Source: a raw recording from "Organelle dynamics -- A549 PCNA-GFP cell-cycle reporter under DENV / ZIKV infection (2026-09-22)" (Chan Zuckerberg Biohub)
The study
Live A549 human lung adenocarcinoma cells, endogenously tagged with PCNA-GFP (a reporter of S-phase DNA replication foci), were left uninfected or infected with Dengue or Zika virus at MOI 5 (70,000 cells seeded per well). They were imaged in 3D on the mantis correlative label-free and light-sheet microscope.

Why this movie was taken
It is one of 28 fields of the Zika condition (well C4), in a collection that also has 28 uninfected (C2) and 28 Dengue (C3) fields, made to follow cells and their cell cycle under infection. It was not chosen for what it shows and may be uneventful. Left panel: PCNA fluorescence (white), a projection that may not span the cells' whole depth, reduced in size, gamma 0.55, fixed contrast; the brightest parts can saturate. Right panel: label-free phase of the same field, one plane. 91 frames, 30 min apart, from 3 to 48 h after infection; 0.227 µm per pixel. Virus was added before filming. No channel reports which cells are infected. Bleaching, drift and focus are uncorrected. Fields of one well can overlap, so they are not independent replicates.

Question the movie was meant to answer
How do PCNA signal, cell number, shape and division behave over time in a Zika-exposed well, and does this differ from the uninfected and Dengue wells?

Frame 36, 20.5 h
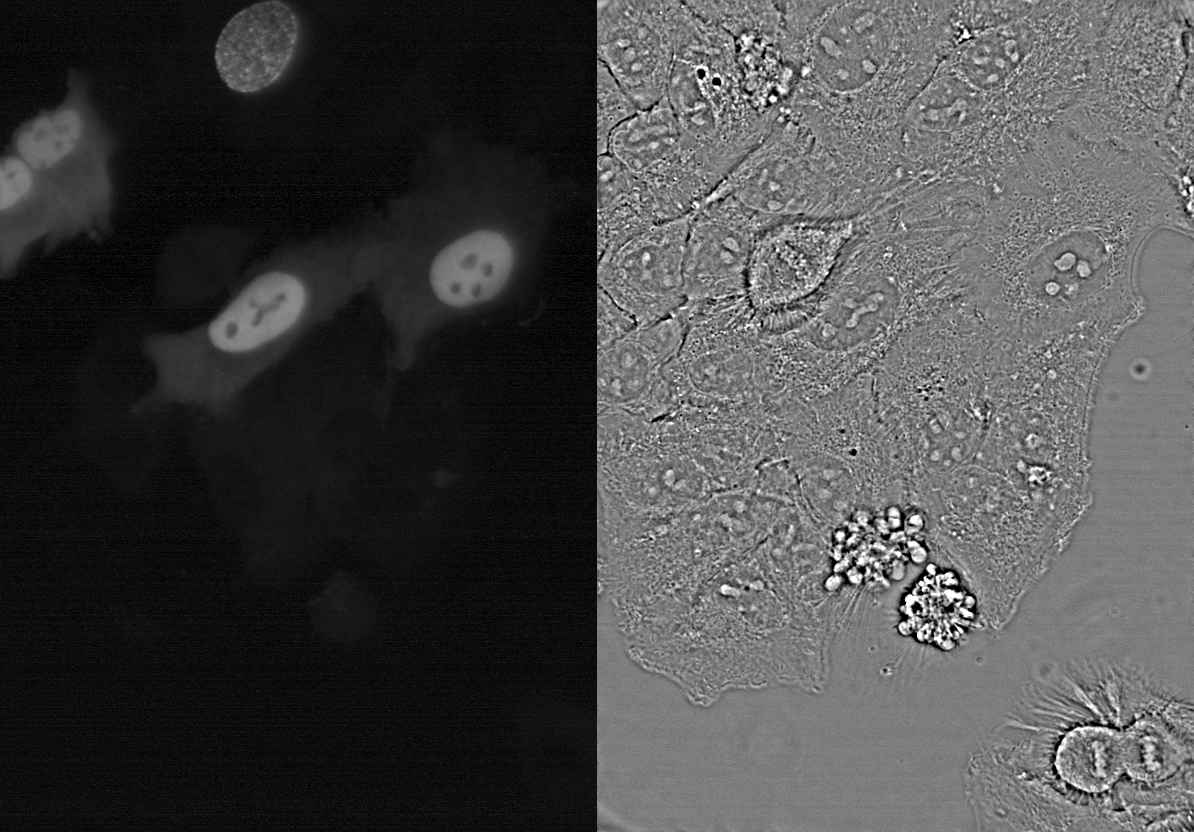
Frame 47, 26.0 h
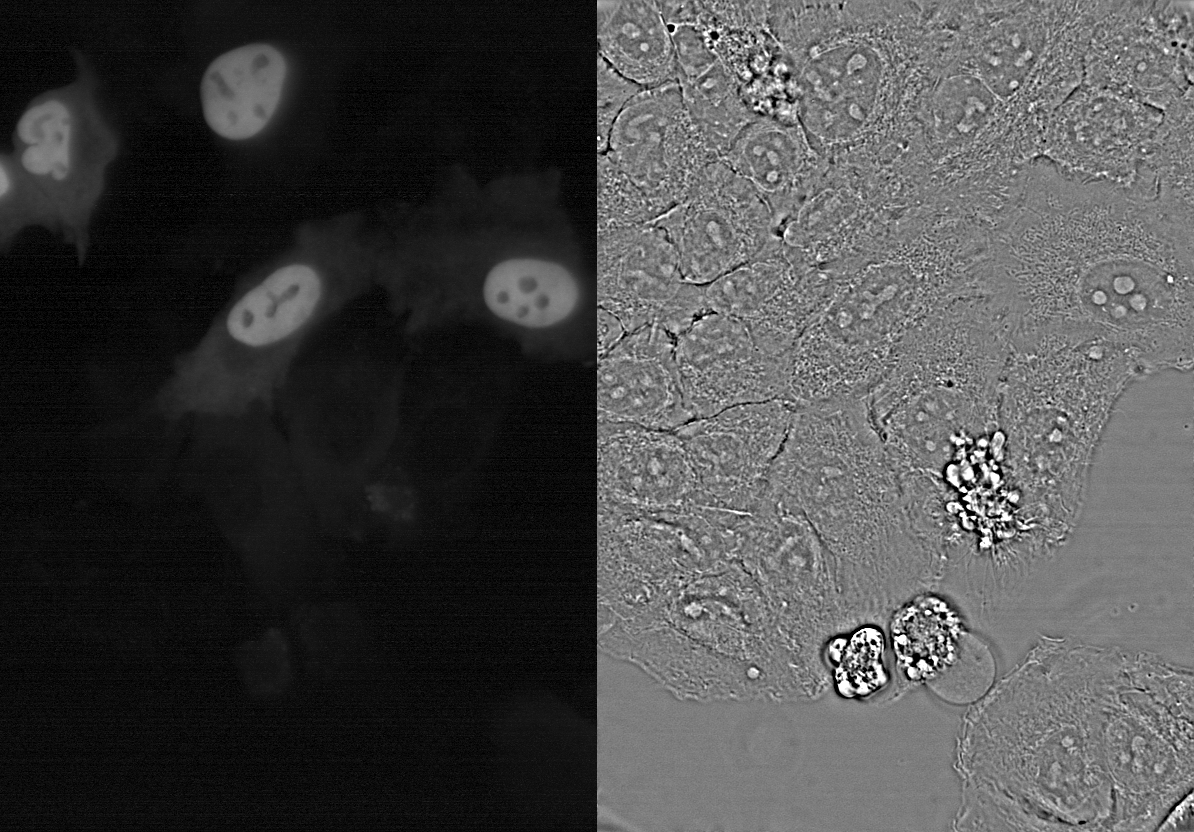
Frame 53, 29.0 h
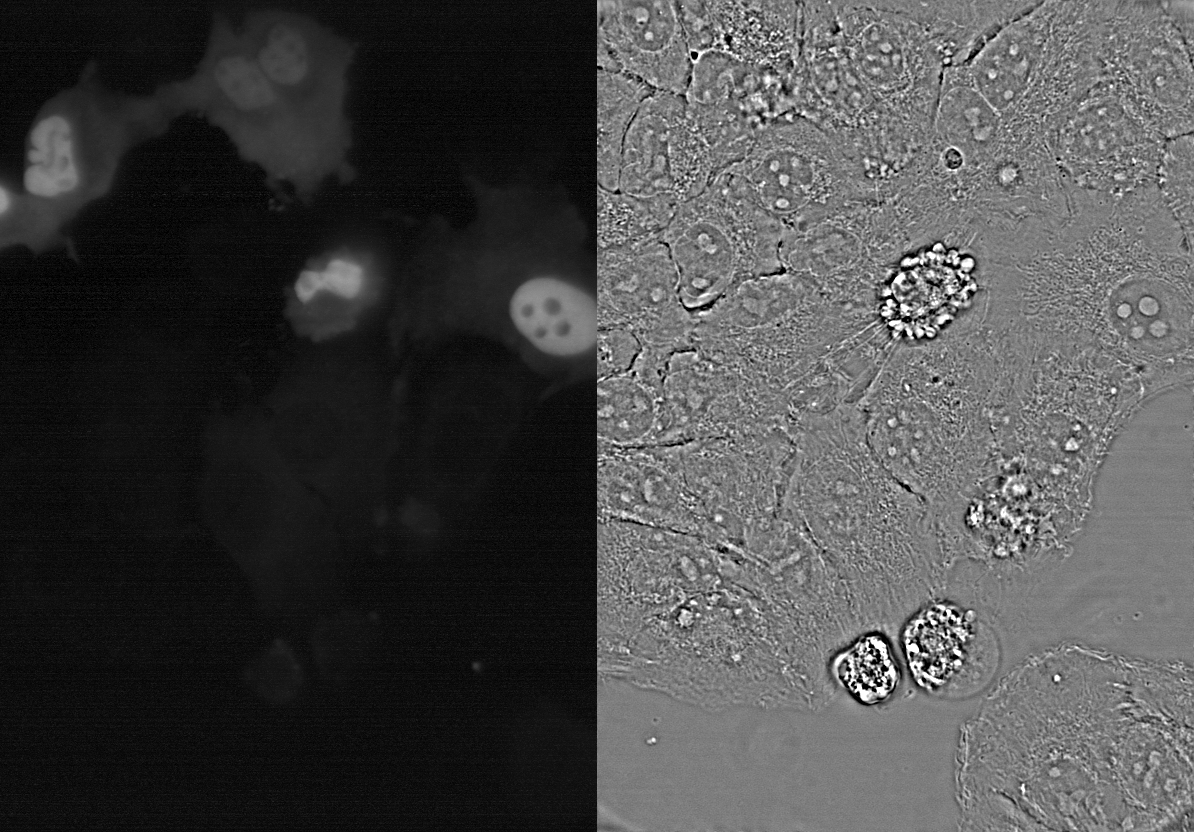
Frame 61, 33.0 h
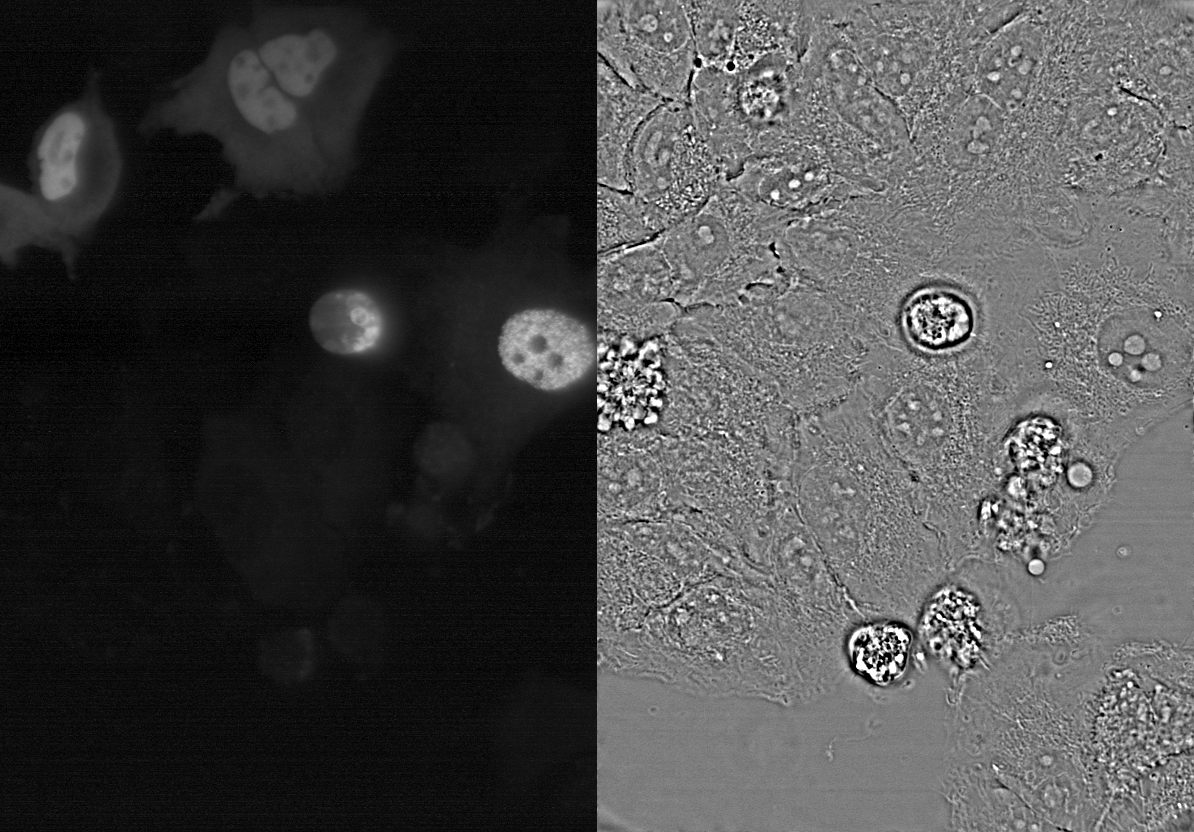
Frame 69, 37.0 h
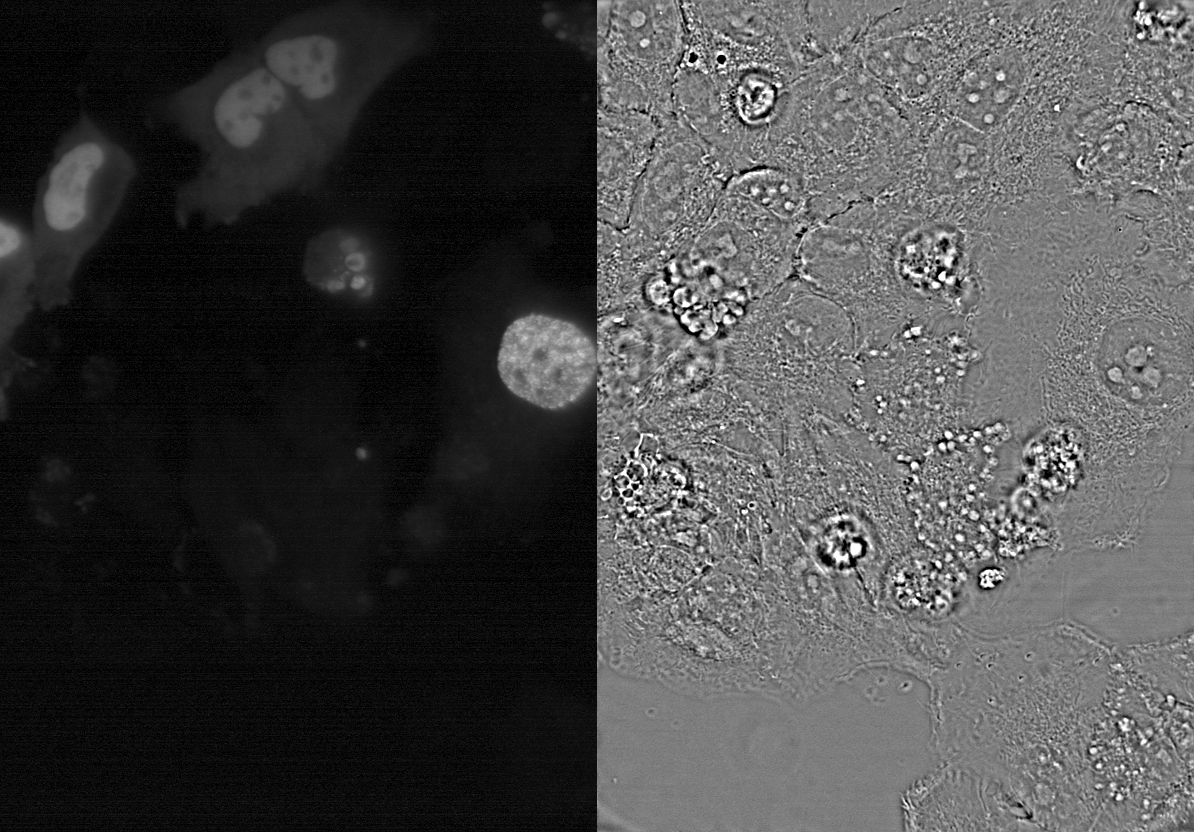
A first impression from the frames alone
Nuclei rebuilt after mitosis are folded or bilobed, while the starting nuclei stayed smooth ovals. Seen: the four labelled nuclei present at 3 h stay smooth and oval in interphase. The upper-left daughter's nucleus is creased by 21 to 24 h and later crescent-shaped. The lower upper daughter is creased at about 30 to 33 h and notched into two lobes at 39 to 48 h. Inference: both well-viewed lineages yield misshapen nuclei, which suggests a fault introduced when the envelope reforms, such as reassembly around expanded ER or viral replication membranes, lamin changes, chromosome missegregation or crowding. The notes treat the fold as one cell's feature, not a before-and-after-mitosis pattern. A549 nuclei can be lobed without virus, and there are only two families.

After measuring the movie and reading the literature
Nuclei can fold after division without virus
In a Zika-exposed lung cancer cell culture, all three daughter nuclei that could be followed became creased or notched after division, but some uninfected daughters folded at least as deeply, so virus is not needed, although too few cells were counted to compare how often it happens.

Tests that decide the idea come first. A blinded count of every division in the three wells, 3D shape, and stains for lamin, DNA, ER and virus were not run; the stains and 3D data are unavailable here and the call limit left no room for the count. So what follows concerns the cells counted, not Zika or A549 in general.

The first reader saw something real. Both dividing mothers are smooth ovals (0.977-0.987), and all 3 of 3 daughters that could be followed fall below 0.95. The upper-left one has sharp clefts and ends as a crescent; the lower upper one keeps a shallow notch (0.953 at 48 h); the third recovers to 0.965-0.98. A labelled nucleus that never divides on film looks smooth to the end, despite three lower automatic readings.

The viral interpretation fails the uninfected control. In C2_0028 both daughters of one mother go from 0.97 to lows of 0.909 and 0.919 within about six hours, then become a tadpole and a bean. In C2_0099 a nucleus reaches 0.864, though its own division was off film. In C2_0178 a fork-shaped nucleus exists at frame 1 and a new daughter is crinkled. Virus is therefore not required.

Several measurements go against a simple version of my reading. A clone of four uninfected daughters stays mainly smooth, giving about 3 of 8 uninfected against 3 of 3 Zika daughters, by mixed methods. The C2_0028 mother is itself notched at frame 30, just before mitosis, so folding is not strictly a post-mitotic trait; the Dengue field has lobed nuclei at frame 1. Folds do not always smooth in S phase: the C2_0099 nucleus is 0.922 at frame 41 and one C4_0085 daughter stays notched.

The Zika daughters show no replication foci by 48 h, yet one uninfected daughter also waits about 29 h, and two of the three Zika nuclei still grow. The crescent beside a PCNA-poor zone fits one-sided Zika clusters in A549, but uninfected crescents occur.

Could imaging produce it? The movie is an 8-bit, reduced, gamma-adjusted projection. Clefts last many frames and move with the nucleus, so noise and saturation are poor explanations. A tilted or folded nucleus, partial depth or overlap could exaggerate notches, especially where sisters touch, and a rounded cell seen from the side could look crescent-shaped. This applies equally to controls. Excerpting two families could inflate a before-and-after contrast.

Nearest known work is lobulated nuclei in uninfected A549 (PMC11647624). Nothing new is established. Verdict: observation real; ordinary shaping likely; cause untested; viral requirement not supported.

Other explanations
(1) Virus needed for a reassembly fault: about 3%. Against: uninfected daughters fold equally deeply at the same stage; one Zika daughter recovers.
(2) Virus raises the frequency or persistence of an ordinary fold: about 10%. For: 3 of 3 Zika against about 3 of 8 uninfected; no S-phase foci in the Zika daughters by frame 91. Against: few, non-independent cells and mixed methods; 2 of 3 Zika nuclei grow and smooth; one uninfected C2_0099 daughter also shows no clear foci for about 29 h; in the other Zika field 2 of 2 daughters enter S within about 6-9 h.
(3) A viral compartment contributes to the late crescent of one cell only: about 20%, compatible with the main explanation for the earlier folds. For: a PCNA-poor zone in the concavity, near/far ratio about 0.6-0.8 at frames 49-67, and a granular oval in phase at 88-91. Against: the ratio is close to 1 in frame 91 and inconsistent between; uninfected crescents beside rounded grey zones occur in C2_0099.
(4) Chromosome missegregation: about 5%; no DNA channel, 30 min frames.
(5) Projection or overlap: see full report; about 5% as the sole cause.
(6) Crowding or sister contact: plausible contributor, untested.

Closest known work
Nearest opened: PMC11647624 (passages): crumpled or lobulated nuclei in cancer cells including uninfected A549, dependent on perinuclear vimentin and raised by TGFb. Same: cell line and shape. Differs: fixed A549 cells, no mother-daughter tracking in the passages read. What is left as new: only an ordinary live example in a few PCNA-labelled families; no new biology is established.
PMC10308086 (passages): excess lamina area allows folds; nuclei are round just after mitosis, then deform. Same: candidate physical cause. Differs: model, no virus.
PMC13288479 (passages): one-sided Zika replication clusters with a vimentin cage in A549; relevant to the late crescent only, nuclear shape not described in the passages seen.
PMC13517270 (keyword read) and PMC10766649 (passages): replication compartment and cytoskeletal remodelling; no post-mitotic folding seen.
PMC13761373 (not opened, abstract only): blebs typically form within 12 h of mitotic exit; similar timing, different structure.

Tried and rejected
Fixed threshold failed on dim nuclei and merged cytoplasm. Half-maximum outlines worked for isolated nuclei. Automatic tracking put both upper daughters on one object; those values were discarded. Seeded watershed suited the Zika cells but cut the C2_0028 pair wrongly; a revised split is valid for frames 33-43 only, so frames 46-60 are by eye. The PCNA exclusion profile was too variable to claim a viral compartment. My earlier statements that the Zika nuclei all stay small, and that folding is equally frequent in controls, are withdrawn: the upper pair grows to about 180-206 µm2, and frequency was not tested.

